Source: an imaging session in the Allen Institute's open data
# Same picture, different cells: how a restless eye reshapes activity in mouse visual cortex

A picture flashes on a screen, and a few cells in primary visual cortex answer it flash after flash. Then the eye jumps a few degrees. Those cells fall almost silent and others take over, although nothing on the screen has changed.

This happened all hour in the mouse described here, which largely ignored its task, ran in bursts, and shifted its eye as it started and stopped. After the largest shifts, primary visual cortex (V1) kept only about a tenth of its pattern of response to a picture. The next area, the lateromedial area (LM), kept about half. Eye position also predicted which cells seemed to favour running, and some cells reported it even when the screen was blank.

## The circuit and the experiment

V1 receives the retinal image through the thalamus. Each of its cells responds to features in a small patch of the visual field, its receptive field, which moves with the eye. LM is a main target of V1, and its cells are known to have larger receptive fields.

This Allen Institute session followed 932 excitatory neurons in one five-month-old male mouse, using the calcium indicator GCaMP6f at about 11 frames per second. Of these, 567 lay at four depths in V1 (77 to 365 µm) and 365 at three depths in LM (71 to 271 µm), mostly in layer 2/3 judging by depth. "Activity" below means calcium events, an indirect measure that misses many spikes.

For an hour, the head-fixed mouse saw natural pictures flashed for 250 ms every 750 ms. One picture repeated, typically about 12 times, and then changed to another from a set of eight. A prompt lick after a change earned water. Occasional flashes were omitted, and five minutes of grey screen came before and after. This was only the mouse's second session with these pictures.

It caught just 10 of 314 changes, the last at minute 22. Early on it often licked too late: in the first 27 minutes, a lick followed within 2.25 s after 36% of changes, against 16% of comparable repeats. Afterwards those figures were 3% and 2%. The mouse was far from drowsy, however. It ran about 835 m, pausing often but briefly, and its pupil widened by about 30% over the hour.

The cells responded sparsely, with about 3% active on a given flash. Two thirds (620) were selective among the pictures, yet the median selective cell answered only 9% of the flashes of its favourite. Just 92, called reliable cells below, answered more than a quarter. Together, the cells identified the picture on 98% of single flashes.

## 1. Eye position shapes which cells answer

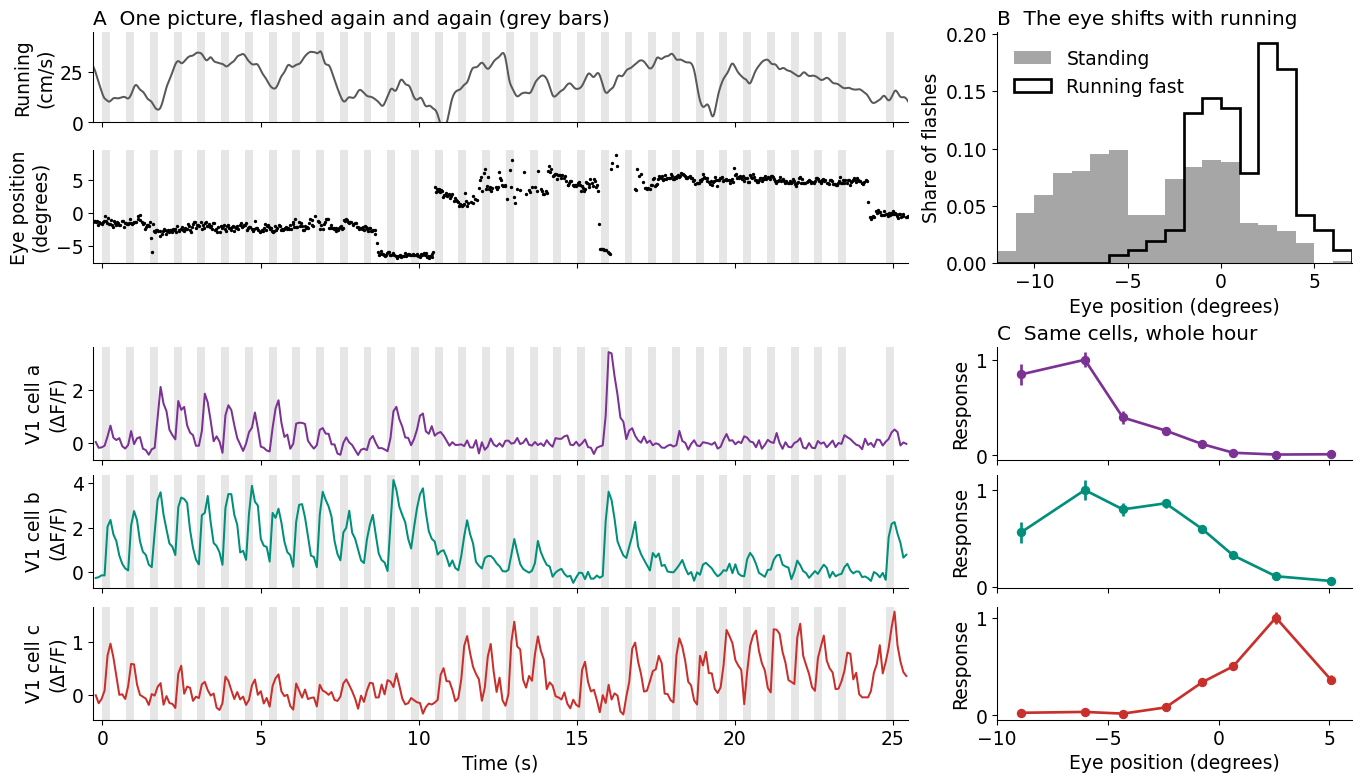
*Figure 1. A: three strongly affected V1 cells during repeats of one picture; ΔF/F is the relative change in fluorescence. Near 16 s, a brief return of the eye revives cells a and b. B: eye position while standing and running. C: the same cells' responses to this picture, scaled to their peaks.*

The eye, trackable on three quarters of flashes, moved mainly horizontally, over a range of about 12°. It made quick jumps, or saccades, of about 6°, roughly ten times a minute. Jumps in one direction came as the mouse sped up and jumps in the other as it slowed, so the eye typically sat about 5.5° further to one side during fast running than during standing. These angles rest on an assumed eye size and may be underestimates. Other work shows that saccades in head-fixed mice accompany attempts to turn the head (Meyer and colleagues, Current Biology, 2020), which may explain their link to changes of pace.

In 60% of selective cells, the response to the favourite picture depended on eye position, over and above running, pupil size and time; chance would give 5%. The share was 66% in V1 and 49% in LM. Between eye positions about 9° apart, the median reliable cell responded 6.6 times more strongly on its better side.

Eye position predicted 17% of the flash-to-flash variance of reliable cells on held-out trials, and 67% in the best cell. Running speed predicted 6%, while pupil size and elapsed time predicted essentially nothing on average. Conversely, the population's response to one flash of a known picture gave away eye position with a median error of about 1°. The cells followed the eye at once, signalling the direction of 96% of 358 jumps on the first flash afterwards.

Movement of the brain is an unlikely cause. The resting brightness of reliable cells differed by a median of only 0.8% between the two sides, and cells in the same field of view preferred opposite sides. Most of the effect also survived allowance for tissue motion and for the glow of surrounding fibres.

The probable mechanism is simple. A cell that fires only when a particular feature falls in its receptive field loses that feature when the eye moves, and another cell gains one. Part of these cells' apparent unreliability is then a faithful response to a changed retinal image.

## 2. V1 loses most of its pattern after a large gaze shift, while LM keeps half

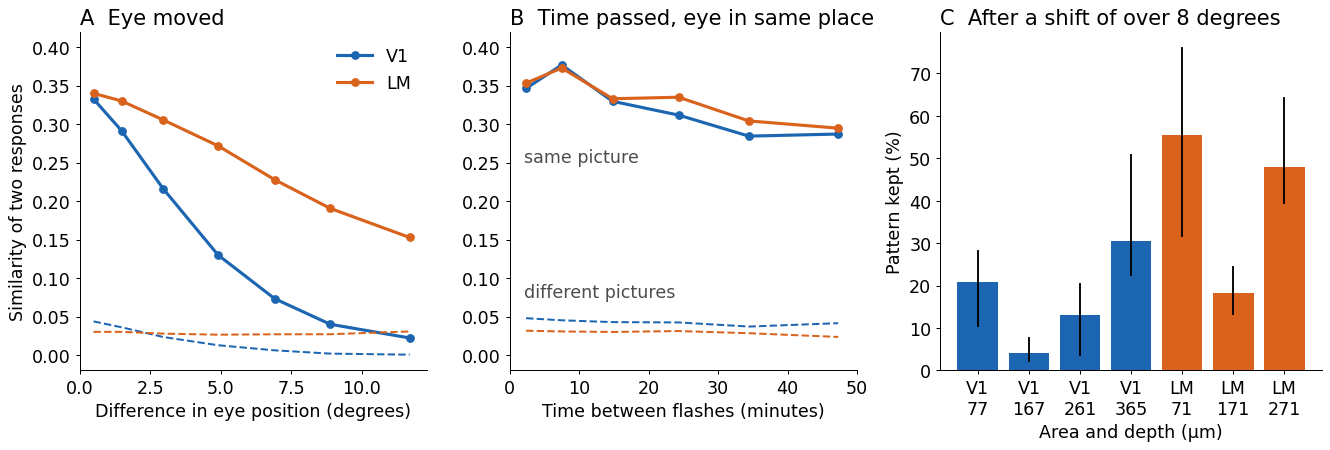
*Figure 2. Similarity is the correlation between the population's responses to two single flashes at similar running speeds: solid lines for the same picture, dashed for different pictures. In C, 100% means that the gap between the two is as wide as with the eye unmoved. Black lines show 95% intervals across cells.*

With the eye in the same place, the two areas repeated themselves equally well: similarity was 0.33 in V1 and 0.34 in LM, against 0.03 to 0.04 for different pictures. A shift of about 4° halved the V1 pattern, whereas LM needed nearly 10°. Beyond 8°, V1 similarity was 0.03 and LM similarity was 0.17, against 0.00 and 0.03 for different pictures across the same shift. V1 thus kept about 11% of its pattern and LM 47%. The contrast held during running, during slow movement or rest, and away from saccades and licks.

This matters to any circuit that listens to these cells. A readout of 300 V1 cells, trained with the eye on one side, named the picture on 88% of new flashes from that side but only 43% from the other. The same number of LM cells went from 94% to 78%. Chance was 12.5%.

LM was not uniformly tolerant. Cells at 271 µm kept 48% of their pattern, but those directly above at 171 µm kept only 18%, within the range of the V1 depths (4–30%). The 56% at 71 µm rested on a few very active cells. With every cell weighted equally, LM as a whole kept 33% and V1 8%.

LM cells probably gain tolerance by pooling V1 inputs that signal similar features at neighbouring positions. Why one depth should show so little is unknown. The two imaged patches may also have viewed different parts of the pictures, and coarse features would survive a shift better than fine ones. Indeed, the picture that drove V1 least drove LM at about its average level. The size of the gap should therefore not be taken as a constant of the two areas.

## 3. Half an hour changes the code less than one typical saccade does in V1

With eye position and speed matched, responses more than 30 minutes apart kept 78% of their short-term similarity in V1 and 83% in LM (Figure 2B). In V1, a shift of the eye by only 3° cost more than that.

Individual preferences were fairly stable. Among reliable cells, 92% had the same favourite picture in both halves of the hour, against 97% for interleaved sets of trials. For all selective cells the figures were 73% and 81%. Between the two sides of gaze, only 63% of reliable cells kept their favourite, against 77–86% within a side.

Overall activity fell by 10% in V1 and 14% in LM from the first quarter of the hour to the last. When early and late flashes were matched for eye position and speed, the V1 decline remained at 9% and the LM decline disappeared.

Some slow change therefore remains. It could be habituation to pictures that were still fairly new, a slight change of focus, or the animal's changing state, which is known to contribute to apparent drift in visual cortex (Sadeh and Clopath, eLife, 2022).

## 4. The eye predicts which cells favour running and which fluctuate together

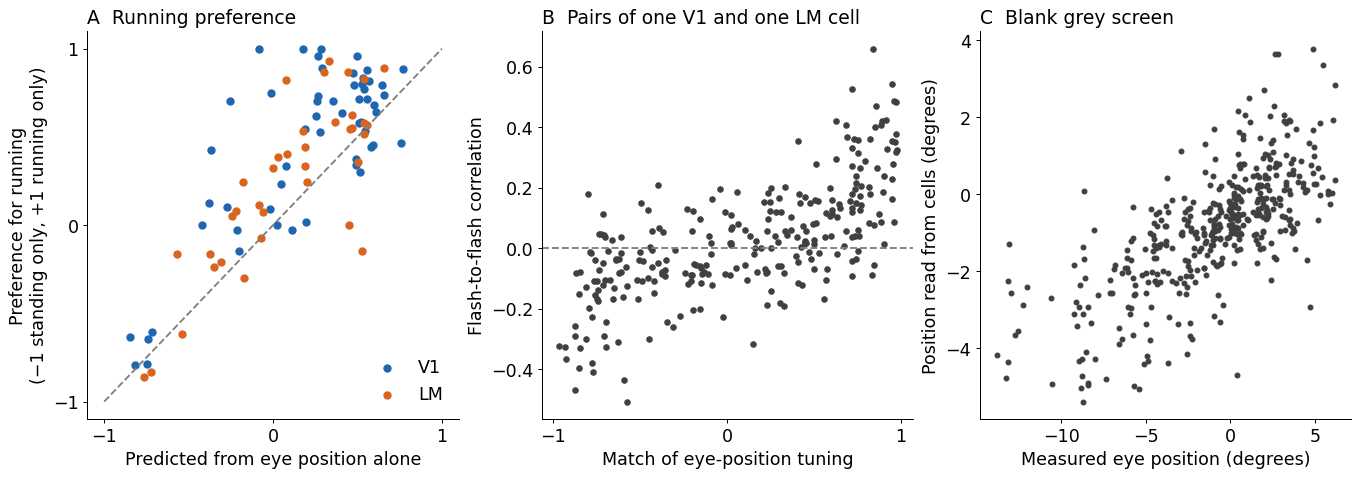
*Figure 3. A: reliable cells' preference for running, against a prediction from their eye-position tuning at intermediate speeds. B: pairs of reliable cells with the same favourite picture. C: eye position read from the population with no picture present.*

Running is known to strengthen visual responses in mouse V1. Here some cells seemed strongly boosted by it and a few strongly suppressed. Their eye-position tuning predicted which was which, with a correlation of 0.80 among reliable cells and 0.60 among all selective cells. Eight reliable cells appeared suppressed, giving a median of 17% of their standing response during running. At matched eye position they gave 78%. For 58 boosted cells, the median gain shrank from 5.5-fold to 2.3-fold.

A real effect of running remained, seen as the upward offset in Figure 3A. In total activity the eye actually hid part of it, because both areas were more active with the eye far to the standing side. Running faster than 20 cm/s raised V1 activity by 54% over standing and LM activity by 7%; at matched eye position the rises were 96% and 27%. V1 stayed high at top speed, whereas LM peaked at 10–20 cm/s and then fell most of the way back. Running thus seems to act in two ways: it raises gain, especially in V1, and it brings an eye position that favours particular cells.

The eye also tied distant cells together. Among 272 pairs of one V1 cell and one LM cell with the same favourite picture, flash-to-flash correlations ranged from −0.54 to +0.64. The match between their eye-position tuning predicted these values on separate trials (correlation 0.69). Pairs with opposite tuning averaged −0.15, as though they inhibited one another, but 0.01 once eye position was allowed for. Pairs with matching tuning fell from 0.19 to 0.09.

The apparent rivalry therefore needs no inhibitory connection. The eye did not explain the areas' overall coupling, however: their total activities correlated at about 0.4 with or without allowance for it. That could come from connections between the areas or from shared arousal.

## 5. Some cells report eye position on a blank screen

If sliding the picture across receptive fields were the whole explanation, a cell's better side should vary from picture to picture, and the effect should vanish without a picture. Neither expectation fully held.

Of 73 cells that clearly depended on eye position for at least two pictures, 65 kept the same better side throughout. Most favoured the standing side, so about 60% would have been consistent by chance. On the grey screen, the activity of 16% of all cells varied with eye position, against 5% expected by chance. A readout trained only during pictures still tracked the eye on grey, with a correlation of 0.71, although it underestimated the size of the excursions (Figure 3C). The correlation was 0.61 after allowing for running, and time-shifted controls stayed within about ±0.13. Both areas carried the signal. It was just as clear after the eye had been still for two seconds (0.75), so it was more than a brief burst after each saccade.

The reliable cells contributed little. They were almost silent on grey, and their difference between the two sides shrank to about 1% of its size with their favourite picture. Their strong switching therefore needs a picture.

The source of the grey-screen signal is open. Mouse V1 is known to receive a non-visual signal about saccade direction from the pulvinar, a thalamic nucleus (Miura and Scanziani, Nature, 2022). A sustained signal about eye position, or about the effort to turn the head, might arrive by a similar route. But a lit screen has edges, and these move on the retina too. A recording in darkness would separate the two explanations.

## 6. Adaptation takes one flash and outlasts interest in the task

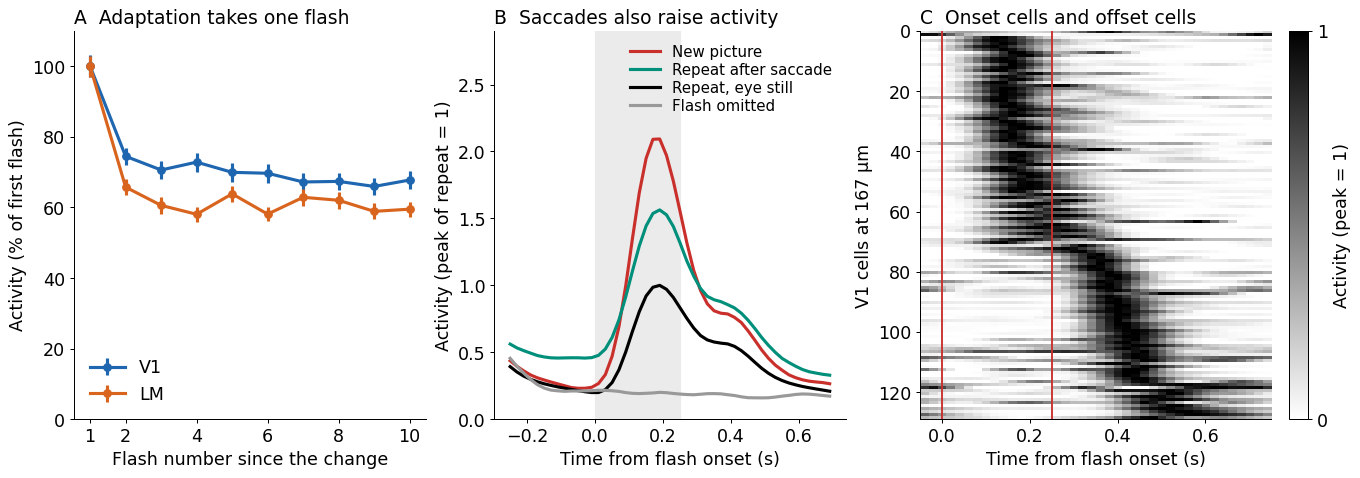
*Figure 4. A: population activity across repeats. B: activity of all cells around a flash (grey band). C: each row is one selective cell's response to its favourite picture, ordered using separate trials; red lines mark the picture's onset and offset.*

The second flash of a picture evoked 75% of the first response in V1 and 66% in LM. Later repeats settled at 68% and 61%. The first flash's advantage barely changed when the mouse gave up: it was 1.48-fold before minute 27 and 1.46-fold afterwards in V1, and 1.70-fold and 1.60-fold in LM. Both areas went on marking changes that the animal no longer acted on, as expected if recently used synapses simply weaken. A quarter of selective cells (158) adapted significantly. Only 27 grew stronger with repetition, not many more than chance would give.

A slower memory was also present. A picture returning within 15 s evoked about 85% of its average first response, and one absent for over 100 s about 113%. This recovery held in both areas after allowing for behaviour and time. The identity of the previous picture left only a faint trace, readable from about 20% of first flashes against 14% by chance. Lingering activity could account for much of that.

Saccades also raised activity. Over a whole flash cycle, a repeat that followed a saccade came with 43% more activity in V1 and 62% more in LM than a repeat with the eye still. Real changes added 58% and 85%. The timing differed, however (Figure 4B). After a saccade, activity had already doubled before the picture appeared, and the rise at the flash was only 1.35 times the usual one, against 2.2 times for a new picture. Saccades on the grey screen raised activity too, by enough to account for two thirds or more of the increase. Most of it therefore seems to be a response to the saccade itself, rather than the picture landing on fresh, unadapted cells.

## 7. A quarter of selective cells answer after the picture disappears

Most selective cells peaked about 0.21 s after the picture appeared. Another 150, or 24%, peaked at about 0.44 s, some 0.19 s after it vanished. The early or late timing of a cell held on separate trials in 95% of cases. These offset cells were most common in V1 at 167 µm, where they made up 41% of selective cells, against 16–28% in the other planes; both groups peaked slightly earlier there (Figure 4C). Offset cells adapted less than onset cells, keeping 86% of their first response against 64%.

The return to grey reverses every local brightness change that the picture's arrival caused, so these cells probably respond to that reversed contrast. A rebound from inhibition is also possible, as is a delayed response to onset, since flash length never varied. In any case, the cortex signals each picture twice, largely through different cells.

A missing flash produced no population burst. Only 14 of 932 cells were more active during omissions than during the preceding flash. Their preference was repeatable, but they also favoured the long grey screen, so pictures may simply suppress them. The population's next response was 12% larger in V1 and 22% larger in LM, consistent with a longer recovery from adaptation. The mouse itself may have noticed. After it had stopped working, it slowed by about 6 cm/s following omissions but not following changes, an unplanned observation that needs repeating.

## What this session suggests

These results come from one mouse and one patch of each area, and the eye was observed, never experimentally moved. Within those limits, the upper layers of V1 described a picture in a form tightly bound to the current direction of gaze, and part of LM held a description that better survived the eye's movements. It is tempting to guess that the frequent saccades made change detection harder for this animal. The information was available, though: a readout trained across all eye positions identified the new picture on 99% of changes, while the mouse responded in time to 3%.

